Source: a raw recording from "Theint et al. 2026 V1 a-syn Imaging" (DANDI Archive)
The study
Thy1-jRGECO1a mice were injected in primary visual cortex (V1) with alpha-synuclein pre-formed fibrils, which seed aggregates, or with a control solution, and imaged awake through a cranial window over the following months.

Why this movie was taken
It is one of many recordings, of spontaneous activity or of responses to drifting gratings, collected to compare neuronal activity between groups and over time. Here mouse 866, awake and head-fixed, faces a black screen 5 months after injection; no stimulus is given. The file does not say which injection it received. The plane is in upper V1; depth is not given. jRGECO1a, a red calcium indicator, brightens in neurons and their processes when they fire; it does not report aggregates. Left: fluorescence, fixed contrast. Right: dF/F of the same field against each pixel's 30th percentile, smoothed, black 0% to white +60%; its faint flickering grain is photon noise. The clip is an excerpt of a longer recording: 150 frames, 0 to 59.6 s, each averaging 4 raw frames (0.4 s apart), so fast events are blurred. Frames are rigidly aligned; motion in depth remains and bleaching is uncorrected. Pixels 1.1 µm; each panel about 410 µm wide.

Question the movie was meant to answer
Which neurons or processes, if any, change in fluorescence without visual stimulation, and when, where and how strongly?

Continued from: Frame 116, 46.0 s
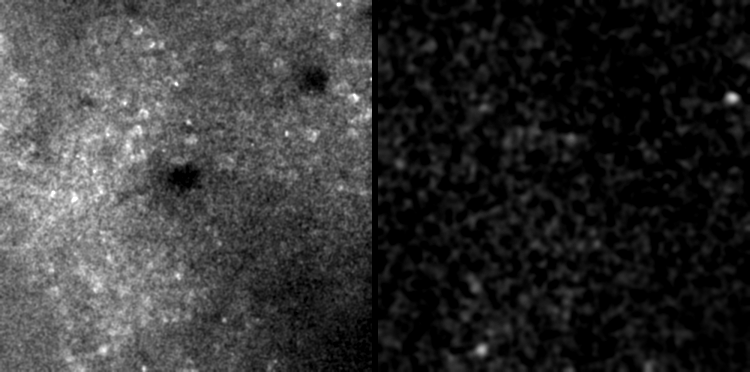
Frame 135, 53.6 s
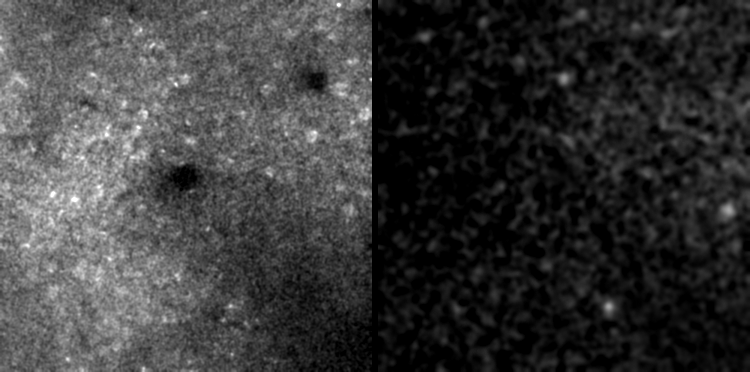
The network settles back into sparse firing, with several elements firing more than once. The neuron beside the upper vessel is still strong at 47.2 s and lost by 48.4 s. A signal lasting at least 1.6 s indicates sustained or repeated spiking. The lower-edge site, faint at 46.4 s, is one of a weak row of spots about 100 µm long at 47.2 s, possibly a dendrite crossing the plane; it alone then rises strongly at 47.6 s and is gone by 48.4 s, so the spots are probably separate elements. The small spot at the edge of the shaded region, active at the start of the clip, flashes once more at 48.0 s.

A ring-shaped, soma-sized profile well below the upper vessel, near the field's edge, brightens strongly at 49.6 s, is quiet at 51.2 and 52.4 s, and rises again at 53.6 s. This fits two bouts of firing; the same cell was raised from 42.8 to 44.8 s.

An element in upper tissue reaches the ceiling at 53.2 s and is fading at 53.6 s, when another at the margin of the shaded region brightens. The neuropil lift at 53.6 s, about 9%, is confined mainly to tissue around the upper vessel, so it is probably local activity.

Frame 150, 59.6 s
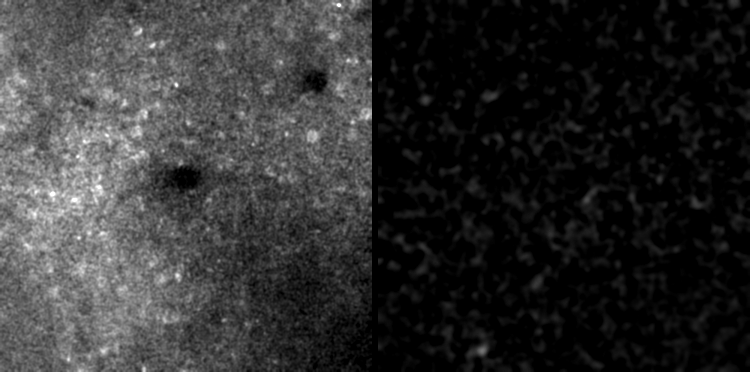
The network winds down from sparse firing to near silence. The soma-sized profile near the edge, well below the upper vessel, peaks at 54.0 s and is still bright at 54.4 s, drops almost to baseline at 54.8 s, rises again at 55.2 to 55.6 s and is nearly gone by 56.0 s. The gap between the peaks shows at least two bouts of spiking. The sites at the shaded margin and in upper tissue are gone by 54.4 s, consistent with shorter firing.

A neuron near the top, a ring about 11 µm wide, brightens strongly at 55.2 s, holds to 56.0 s and is quiet by 56.8 s, so it too probably fires a train of spikes. At 57.6 s neuropil around the upper vessel lifts gently, by about 8%, with two spots at the upper left, then subsides by 58.0 s. The cell bodies and vessels stay as they were, so shared local activity is the likely cause.

By 59.6 s only a weak lower-edge spot and fainter upper-left traces remain. Baseline brightness in quiet periods has not fallen since the start, so bleaching does not explain the quiet.

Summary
In V1 of this awake mouse, pyramidal neurons keep firing without a visual drive. Spikes admit calcium, jRGECO1a brightens, and the signal fades as calcium is cleared. The network began quiet (0.0 s) and for most of the minute showed sparse, staggered events in single somata or processes (0.8–5.6, 14.4–30.0, 38.0–44.8 and 47.2–57.6 s). Several lasted 1.5 to 2 s. Since jRGECO1a signals halve in 0.11 to 0.18 s in V1 of Thy1 lines [PMC6181368], these must be bursts or sustained spiking.

Broad neuropil rises of about 10 to 23% interrupted this state near 7.6, 13.6, 30.8, 32.8, 34.8–36.4 and 45.2 s, with a few much brighter sites. Most then fell within 0.4 to 0.8 s, as fast calcium clearance allows. The tissue often slipped sideways by about half a micrometre, but cell bodies stayed in focus with unchanged contrast and almost nothing dimmed, so the rises were probably shared activity more than depth shifts. The network fell nearly silent at 37.2 s and again at 59.6 s; baseline brightness did not drop, so bleaching is not the reason.

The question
The movie answers this largely. About thirty small sites, mostly in left-hand and upper tissue, changed without stimulation, several reaching the +60% display ceiling, so their true peaks are unknown. The best evidence for firing comes from sites active while the surrounding tissue was quiet: 20.8, 23.2, 42.4–44.0 and 54.0–55.6 s. Many active sites are 10 to 14 µm wide and several are rings with dark centres that persist in quiet periods, so they are probably cell bodies; the smallest could be dendrites or axons. The broad rises show timing and extent clearly, but their trigger was not recorded, and a depth shift of a micrometre or so cannot be excluded. One mouse of unknown injection says nothing about alpha-synuclein.

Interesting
First, the same sites near the left edge, near the top, above the central vessel and near the lower left brighten 20 to 80% above their surroundings in all six broad rises, and one beside the upper vessel joins in five, sometimes later. In a grating recording of the same field (rec_16236210) this group lit with the larger neuropil rises but not with two smaller ones. They behave as a recurring ensemble. Confidence is moderate to high for the recurrence; whether the cells are connected or share an input is unknown. Faster imaging, with stimulation of single members, would test it.

Second, broad rises tend to come with slight movement. Running or arousal might both displace the brain and activate axons, but this is a guess: in other mice, locomotion in darkness had little overall effect on V1 pyramidal activity [PMC5946730]. Recording pupil, face and locomotion alongside a structural channel would test it.

Third, some small spots stay bright at 0.0, 14.4, 37.2 and 59.6 s with little dF/F. They could be silent processes, lipofuscin, or indicator in lysosomes, where jRGECO1a accumulates in V1 neurons [PMC4846379]. Their persistence is clear, their identity unknown. Spectral imaging and LAMP1 staining of the same tissue could decide.

